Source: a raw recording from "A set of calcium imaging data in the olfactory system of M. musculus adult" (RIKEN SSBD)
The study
In vivo two-photon GCaMP imaging of the adult mouse olfactory system (sensory neurons, their axon terminals in olfactory bulb glomeruli, and mitral/tufted cells), comparing activity during nasal airflow and during odors at several dilutions.

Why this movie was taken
It is one trial of many and was not chosen for what it shows. A living, tracheotomized mouse receives artificial sniffing (one cycle per 0.6 s, inferred) and benzaldehyde 1:100 for 12 s. Mitral/tufted cells, probably their dendrites in glomeruli (inferred), carry GCaMP3, brighter when calcium rises. Narrow strips were scanned fast to follow single sniff cycles. Both panels show the same 509 x 24 µm strip. Top: gray fluorescence, lightly smoothed. Bottom: dF/F against the mean of 48-53 s, blurred by 4 µm: black no change, red +30%, yellow +80%, white +150% or more, blue -25%, cyan -50%. There are 264 frames, 0.106 s apart, each the mean of 3 scans, covering 48.0-75.9 s of an 81 s recording. Odor onset was not recorded; about 55 s is an inference, so offset would be near 67 s. No breathing trace, motion correction or bleaching correction; tissue shifts can mimic dF/F changes.

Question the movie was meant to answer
Does fluorescence along the strip change around the odor period or with the sniff cycle, and if so where, when and in which direction?

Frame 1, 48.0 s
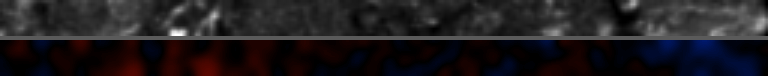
Mitral and tufted cells are the output neurons of the olfactory bulb. Each normally sends one apical dendrite into a single glomerulus, where its tuft receives glutamate from sensory axons that share one odorant receptor. Periglomerular and granule cells inhibit them, so an odor can excite some output cells and suppress others. GCaMP3 reports the calcium that enters during depolarization and spiking, but slowly enough to blur activity at a 0.6 s sniff cycle. Airflow alone can also drive this circuit, since many sensory neurons respond to mechanical stimulation, so artificial sniffing may give it a rhythm before any benzaldehyde arrives. The trial asks what the odor adds to that rhythm, and where.

At this moment the tissue is probably in its pre-odor state, with air being drawn through the nose. Resting GCaMP3 outlines a fine mesh, probably dendrites, with a few brighter processes and dark gaps that could be vessels or unlabelled cell bodies. Calcium signal is slightly above the baseline mean around the brightest processes and modestly below it in the neuropil beyond the darkest gap. These weak, opposite departures could reflect sniff phase, ongoing activity, noise or slight tissue movement; one frame cannot separate them.

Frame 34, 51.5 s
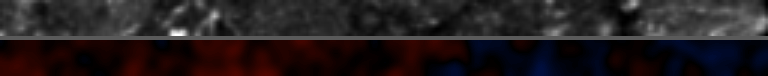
Before the presumed odor onset, the output-cell network already follows the nasal airflow. On the far side of the bright processes from the dark gap, GCaMP3 signal rises and falls about every 0.6 s, peaking near 48.5, 49.2, 49.8, 50.3, 51.0 and 51.5 s, with swings of roughly ±6% around the mean. That is the artificial sniff period, so sensory neurons excited by moving air probably release glutamate onto these tufts in each cycle. In other work, patterned airflow without odor drives sensory axons in about half of all glomeruli (PMC13116878), and many tufted cells lock to sniffing (PMC7378796).

Tissue around the bright processes fluctuates in step, but the rhythm fades toward the dark gap and is about 1% beside it. This unevenness argues against the whole tissue bobbing, and lateral movement is only about 0.1 µm; small local depth shifts tied to the sniff remain possible. Beyond the gap, changes are irregular: a brief +7% at 48.6 s, slightly low values to 49.7 s and about +5% around 50.4-50.8 s. No sustained response has begun by 51.5 s.

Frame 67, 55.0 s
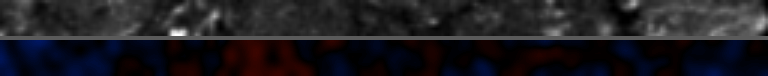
Output cells on the far side of the bright processes keep cycling with the airflow, still with no odor response. GCaMP3 there peaks near 52.1, 52.8, 53.3, 53.9 and 54.6 s, each time only about 4-8% above its mean, and falls 5-8% below it in between. The regular 0.6 s spacing supports airflow-driven input repeated in every sniff, rather than input that waxes and wanes over several seconds. The bright processes share this rhythm, whereas tufts beside the dark gap stay within a few percent of baseline, so glomeruli may differ in how strongly moving air drives them.

Beyond the dark gap, the neuropil does not follow the sniff clearly. It reaches about +7% at 52.9 s, sinks to about -8% at 54.4 s and is near -2% by 55.0 s. Inhibition, reduced input or a small focal shift could explain this, but such brief recovery argues against steady suppression. The weak mixed pattern at 55.0 s falls within pre-odor variability.

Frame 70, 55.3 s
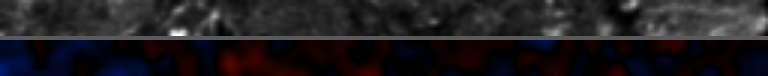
The output neurons show no clear benzaldehyde response yet, even though this interval spans the presumed onset. GCaMP3 signal on the far side of the bright processes goes from about -3% at 55.0 s to +4% at 55.2 s and back to -2% at 55.3 s. This is one more cycle of the 0.6 s airflow rhythm, arriving on schedule and no larger than before, so it needs neither odor nor a sudden focal shift to explain it. The small size of the swing also means that GCaMP3's decay over hundreds of milliseconds is no obstacle.

On the gap-facing side of the bright processes, the neuropil stays weakly elevated, reaching about +6% at 55.2 s. That is slightly above its earlier cycles, but too little to call depolarization by odor. Beyond the dark gap, signal drifts only from slightly low to near baseline.

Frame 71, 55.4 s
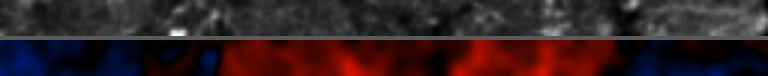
Output-cell tufts between the bright processes and the dark gap now take up calcium together, the first change here that looks like an odor response. Within one 0.1 s frame, GCaMP3 signal rises from near baseline to about +15% beside the gap and +10% beside the bright processes, over a stretch of about 250 µm. It stops sharply at both borders.

Such a rise fits the first benzaldehyde-laden sniff: sensory axons would release glutamate onto tufts, and depolarization would open calcium channels. A dimmer zone, near +7%, separates two domains each slightly over 100 µm wide, perhaps neighbouring glomeruli driven in the same sniff.

The side beside the gap had shown almost no airflow rhythm, so a rise of this size stands well outside its earlier range, while steady bright processes argue against a uniform tissue shift. Persistence or return with later sniffs would be the test. The far side sits near -4%, as expected at this point of its 0.6 s cycle, so it does not yet show inhibition.

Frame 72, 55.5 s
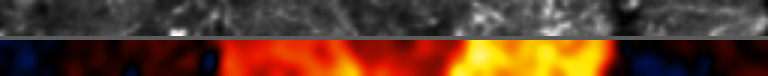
Tufts in the domain bordering the dark gap load calcium steeply, which strengthens the case for a benzaldehyde response. In one 0.1 s frame, GCaMP3 signal there climbs from about +15% to roughly +75%, and near +100% in places, while the domain beside the bright processes reaches about +35%. The fine processes near the gap brighten in place, so calcium entry explains this far better than movement.

Both domains began rising in the same frame but now differ in strength, as expected of neighbouring glomeruli whose receptors are driven unequally by one odor. Unequal GCaMP3 expression or resting calcium could also contribute. Between them, a zone tens of micrometres wide also rises, from about +7% to +20%, perhaps a more weakly driven glomerulus, or neuropil catching out-of-focus light.

The outer borders have not spread, so excitation remains local. The flanks stay near baseline, with no clear inhibition yet.

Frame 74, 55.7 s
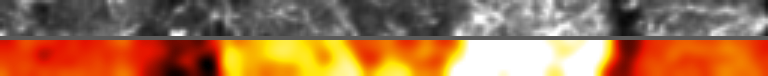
Output-cell tufts outside the central domains now join the response, about 0.2 s after those domains began to rise, so excitation stayed local for only a moment. Beyond the dark gap, GCaMP3 signal goes from baseline to about +20% at 55.6 s and +45% at 55.7 s. The far side of the bright processes climbs from baseline to +16% and then about +37%, three times its largest airflow-driven peak, so it is responding to the odor too.

In other work, interneurons of one glomerulus start within tens of milliseconds of each other, while different glomeruli spread over about 150 ms, probably following their sensory input (PMC6397951). That could explain this order, though slower excitation through local circuits is possible. Scattered light from the strong domains is unlikely to be the main cause, because the bright processes and dark gap between them and the flanks stay below about +20%.

The gap-bordering domain now reaches +150% or more, its display limit, and its neighbour about +75%. No suppression is visible.

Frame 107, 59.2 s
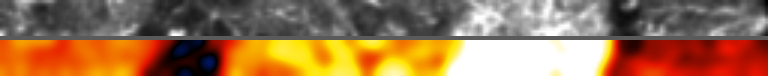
The odor response now comes as a train of sniff-sized calcium waves, and each group of output-cell tufts keeps its own size and timing. From 55.8 s the far side, both central domains and the tissue beyond the gap rise and fall every 0.6 s, with larger swings than before the odor, as expected if each artificial sniff delivers a fresh dose of benzaldehyde. The flanks peak roughly 0.1 s after the central domains in these cycles, in the same order as the first responses.

The neighbour's peaks fall from about +99% at 56.3 s to +65-70% by 58.7 s, and the far side's from about +80% at 56.5-57.0 s to +65%. Beyond the gap, the peak is near +70% at 56.4 s, then about +40%, with troughs of +10-20% between sniffs. The intermediate zone cycles at about +55-85%. The gap-bordering domain sits at the display limit, but its fluorescence still dips with each sniff and its peaks have fallen by less than about 10%, so it has adapted little. Unequal receptor adaptation or local inhibition could explain these different declines.

Around the bright processes the signal returns to baseline on average. Small patches near -10% coincide with tissue sliding by a few tenths of a micrometre, so they do not show inhibition.

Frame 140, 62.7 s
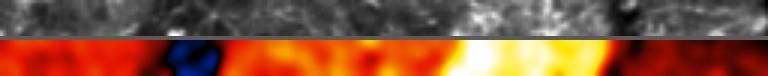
Output-cell tufts lose calcium gradually from sniff to sniff while benzaldehyde is presumably still present, so the response is adapting rather than ending. The gap-bordering domain keeps its 0.6 s rhythm, but its peaks shrink by about a fifth and its troughs drop clearly below the display limit, deepest on its gap-facing side. The neighbour still reaches about +60-70% in each sniff and falls to +35-45% between sniffs; the intermediate zone's peaks decline from about +75% to +55%, and the far side's from about +60% to +50%. Receptor adaptation probably contributes, since after long odor exposure glomeruli respond less to odor but normally to nerve stimulation (PMC4585128). The bulb itself can also adapt when sensory input stays stable (PMC8474650).

Beyond the gap there is no such decline: peaks grow from about +38% at 59.4 s to +55% at 60.6-61.8 s, then return to +38% by 62.4 s, with troughs of +15-30%. The simultaneous low at 62.6-62.7 s is one shared sniff trough.

The region around the bright processes averages near baseline and follows the sniff by a few percent. Its dark patches of about -10% sit where the processes have slid by up to about 1 µm, so movement probably explains much of them.

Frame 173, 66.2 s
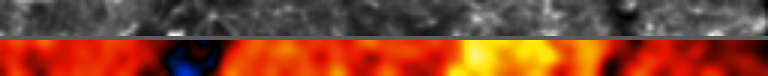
Output-cell tufts keep answering every sniff as the presumed odor period nears its end, but the strongest group weakens in a step. In the gap-bordering domain, GCaMP3 peaks near +125-135% in the sniffs up to 64.1 s, then only about +85-90% at 64.8 and 65.4 s, before a partial return to about +107% at 65.9 s. Between sniffs it falls from about +90% to as low as +50% at 65.1 s. Its gap-facing side cycles in step at lower amplitude, so one input probably drives the whole domain. Receptor adaptation or uneven odor delivery could cause the step.

The other groups are steadier. The neighbour peaks at about +50-68%, the far side at about +40-50%, and tufts beyond the gap at about +40-60%, falling to +20% between sniffs. The large sniff swing there exceeds any slow trend.

Slow sideways drift has reached about 1 µm along the strip. It makes the signal patchier and probably accounts for much of the darkening at the bright processes, whose average stays near baseline. Drift this slow and small cannot produce the repeated 0.6 s waves.

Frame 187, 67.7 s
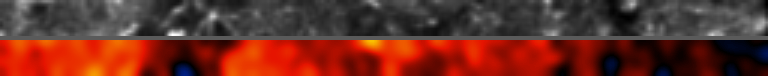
The train of odor-driven waves now stops near the gap, as if the next sniff no longer carried enough benzaldehyde. In the gap-bordering domain, GCaMP3 peaks near +75% at 66.5 s, falls to +40% and peaks again near +67% at 67.2 s. It then falls to about +20% by 67.7 s, when its next rise should be under way. Tufts beyond the gap do the same, from about +50% at 67.2 s to near baseline, and the neighbour drops from about +57% to +30%.

The two peaks continue the 0.6 s rhythm present since onset, so they are successive sniffs. The last one comes about 12 s after the response began, which matches the stated exposure. The fall takes a few tenths of a second to halve, within the range of GCaMP3's own decay of 1-5 per second (PMC4630588), so calcium entry may have ended abruptly.

The far side instead rises again to about +37% at 67.7 s, one sniff later. Its input therefore lasts longer, perhaps because its receptors respond to less odor or its sensory axons fall silent more slowly.

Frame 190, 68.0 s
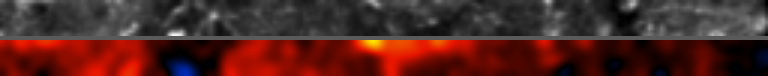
Output cells on the far side of the bright processes now lose calcium too, so nearly the whole strip is leaving its odor-period state. GCaMP3 there holds near +37% at 67.8 s, then falls through +28% to about +19% by 68.0 s. The fall comes at the point of the 0.6 s cycle where this tissue normally troughs, so it may be the end of one sniff wave rather than its final exit. Meanwhile the neighbour domain slips from about +30% to +18%, and the gap-bordering domain from about +20% to +10%, with no new wave in either. This fits sensory drive fading as benzaldehyde clears, while the far side still receives some input.

One small spot in the intermediate zone stays near +65-75%, perhaps a dendrite or cell that keeps firing or clears calcium slowly. It lies at the strip's edge, so a structure shifting slightly into view could contribute. Beyond the gap, tufts hover around baseline.

The region around the bright processes averages near zero. Its dark patch, down to about -15%, follows the displaced bright structure, so movement explains it better than inhibition does.

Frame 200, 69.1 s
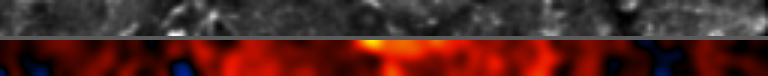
Output cells on the far side of the bright processes wind down in shrinking sniff-sized waves, while the rest of the strip stays in a weak after-response. After 67.7 s, GCaMP3 there peaks at about +27% near 68.3 s and +15% near 68.9 s, then reaches about +7% by 69.1 s. The peaks keep the 0.6 s spacing, so airflow probably still brings a declining amount of odor to its receptors, or leaves only the airflow drive seen before odor.

The gap-bordering domain sinks to about +7% at 68.3 s, then climbs to about +20% by 69.1 s, the first sign of renewed calcium entry there. Tufts beyond the gap stay within a few percent of baseline, with small darker patches, so no real opposition between the two sides is established.

The neighbour domain holds near +15-20%. The edge spot in the intermediate zone stays near +70%, with roughly +40% around it, suggesting locally persistent firing or slow calcium clearance, though a small shift of structure could add to it. The bright processes keep pulsing weakly with each sniff.

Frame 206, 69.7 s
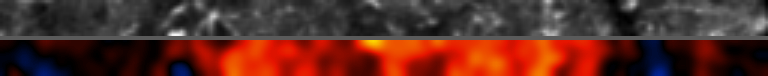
Output-cell tufts in both central domains regain calcium in sniff-sized steps, so the after-response is waxing rather than simply draining away. In the gap-bordering domain, GCaMP3 rises to about +29% at 69.2 s, slips to +20% at 69.5 s, and reaches +35% and still climbing at 69.7 s, while the neighbour goes from about +17% to +30%. A rise with each cycle suggests that airflow still drives the circuit, perhaps carrying residual benzaldehyde, or that the odor ended later than inferred.

Neuropil by the bright processes peaks at 69.0 and 69.5-69.6 s, also about one sniff apart, about 0.2 s before the gap-bordering domain rises. The two groups therefore share a rhythm but not a phase. Differences in sensory latency between glomeruli could produce this, whereas movement of the whole tissue would be expected to shift both together. Beyond the gap, tufts touch about +10% at 69.2 s and otherwise stay near baseline, with one darker patch.

The edge spot stays near +70%, consistent with local persistence. The far side only pulses weakly, a few percent above baseline.

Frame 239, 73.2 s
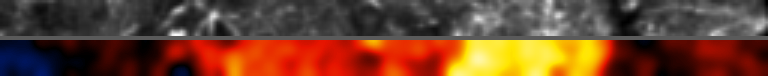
Output-cell tufts in the gap-bordering domain switch back on strongly, step by step with each sniff, several seconds after the presumed odor offset. GCaMP3 there peaks near +45% at 69.9 s, +53% at 70.5 s, +73% at 71.0 s, +80% at 71.6 s, +87% at 72.2 s and +99% at 72.8 s, falling by about 8-25 points between peaks. The mesh brightens in place and the domain's sharp borders reappear, so renewed calcium entry explains this better than movement. The gap-facing side rises in the same cycles at about three-quarters of the height, which favours one glomerulus.

These waves come at a different point of the cycle. During the odor this domain peaked together with the bright processes; now it peaks 0.2-0.3 s after them. In other work, mitral-cell excitation comes later at lower odor concentration (PMC6306510), so weak residual odor could explain the delay, but an off-response or drive in another phase of airflow could too.

The neighbour stays near +20-40%, with little sniff rhythm, although benzaldehyde first drove both domains together. A full second odor pulse is therefore unlikely. Beyond the gap, tufts dip to about -10% at 70.7-71.3 s, then recover, so no lasting inhibition accompanies the rise. The edge spot stays near +60-70%.

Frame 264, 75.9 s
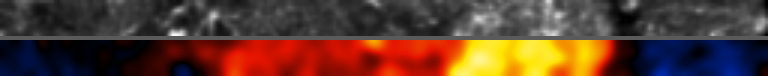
Output-cell tufts in the gap-bordering domain keep their calcium high to the end of the clip, almost 9 s after the inferred odor offset. GCaMP3 averages about +85% there and still pulses every 0.6 s, between roughly +75-80% and +90-95%, within fixed borders. GCaMP3's fluorescence decays at about 1-5 per second (PMC4630588), so this level implies continuing calcium entry. The sniff-paced pulses suggest that airflow still delivers part of the drive, from residual odor or mechanical stimulation, on top of a more sustained component that self-sustaining glomerular activity could provide. The neighbour domain holds near +30-40% and weakens to about +26% at 75.9 s, so it too has not returned to baseline.

Beyond the gap, tufts drift from about +10-14% at 73.3 s to baseline by 74.0 s and about -8% by 75.9 s. Lateral inhibition could do this, but the high activity began well before the dip, so the link is weak; reduced airflow drive, bleaching or slow focal drift remain possible. The far side cycles with the sniff by about 5% around baseline, much as it did before the odor.

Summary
Mitral and tufted cells receive glutamate from sensory axons in glomeruli, and local interneurons restrain them; GCaMP3 reports the resulting calcium entry. From 48.0 to 55.3 s, tissue on the far side and around the bright processes rose and fell by about 5% every 0.6 s, probably driven by nasal airflow. At 55.4 s, two sharply bordered domains between the bright processes and the dark gap took up calcium together, consistent with benzaldehyde arriving. Both flanks followed by 55.6-55.7 s, while the gap-bordering domain passed the display limit. For the next 12 s, nearly every responding group produced a calcium wave in each sniff. Wave size declined unevenly, probably through receptor adaptation and inhibition, except beyond the gap, where it held. The waves near the gap ended after 67.2 s, close to the inferred offset; the far side wound down in shrinking waves by 69.1 s. The gap-bordering domain then rose again in sniff-paced steps and pulsed near +75-100% until 75.9 s.

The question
The movie answers both parts. Fluorescence changes strongly and upward around the odor period: onset at 55.4-55.7 s, uneven adaptation through 67.2 s, and a collapse by about 67.7 s that leaves the far side until 69.1 s. It also follows the sniff: a 0.6 s rhythm runs through almost the whole odor period, with about 20 successive waves. Before odor it is weak and mostly on the far side and at the processes; during odor it grows to roughly ±10% or more in most responding groups. The gap-bordering domain is strongest. The flanks peak about 0.1 s later in each cycle. No inhibition is shown: the region around the bright processes averages near baseline, and its small dark patches coincide with tissue sliding by up to about 1 µm. The steady pulsing of a few percent at the processes could be partly depth movement, and with no breathing trace the inhalation phase is unknown. Other trials of the series repeat the response, its end near 67.5 s and the late rise. Attribution to benzaldehyde is strong but inferred, because odor times were not recorded and there is no blank trial here.

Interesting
1. The gap-bordering domain reactivates selectively after about 69 s, and its sniff waves now peak nearly half a cycle (about 0.28 s) later than during odor, while the rhythm at the processes keeps its phase. Three other trials show the same rise and the same shift, so I am confident that it occurs, but not why. Weak residual odor with longer latency, an off-response, or drive in another airflow phase could explain it. A measured odor and airflow trace, a blank, and imaging of sensory terminals would separate these.

2. A small spot at the strip's edge in the intermediate zone stays near +65-75% from 67.7 to about 72 s while its surroundings fall. It recurs in the other trials, so it is not noise. It may be one cell or dendrite that keeps firing or clears calcium slowly, but the tissue also shifts during the odor and could bring a bright structure into view. Wider structural imaging and targeted electrical recording would test it.

3. The central domains lead the flanks by about 0.2 s at onset and by roughly 0.1 s in later sniffs. Glomerulus-specific sensory latency is the likeliest cause (in other work, onset times differ between glomeruli over about 150 ms, PMC6397951); slower lateral excitation is possible. The order recurs across trials. Sensory-terminal imaging across dilutions would test it.

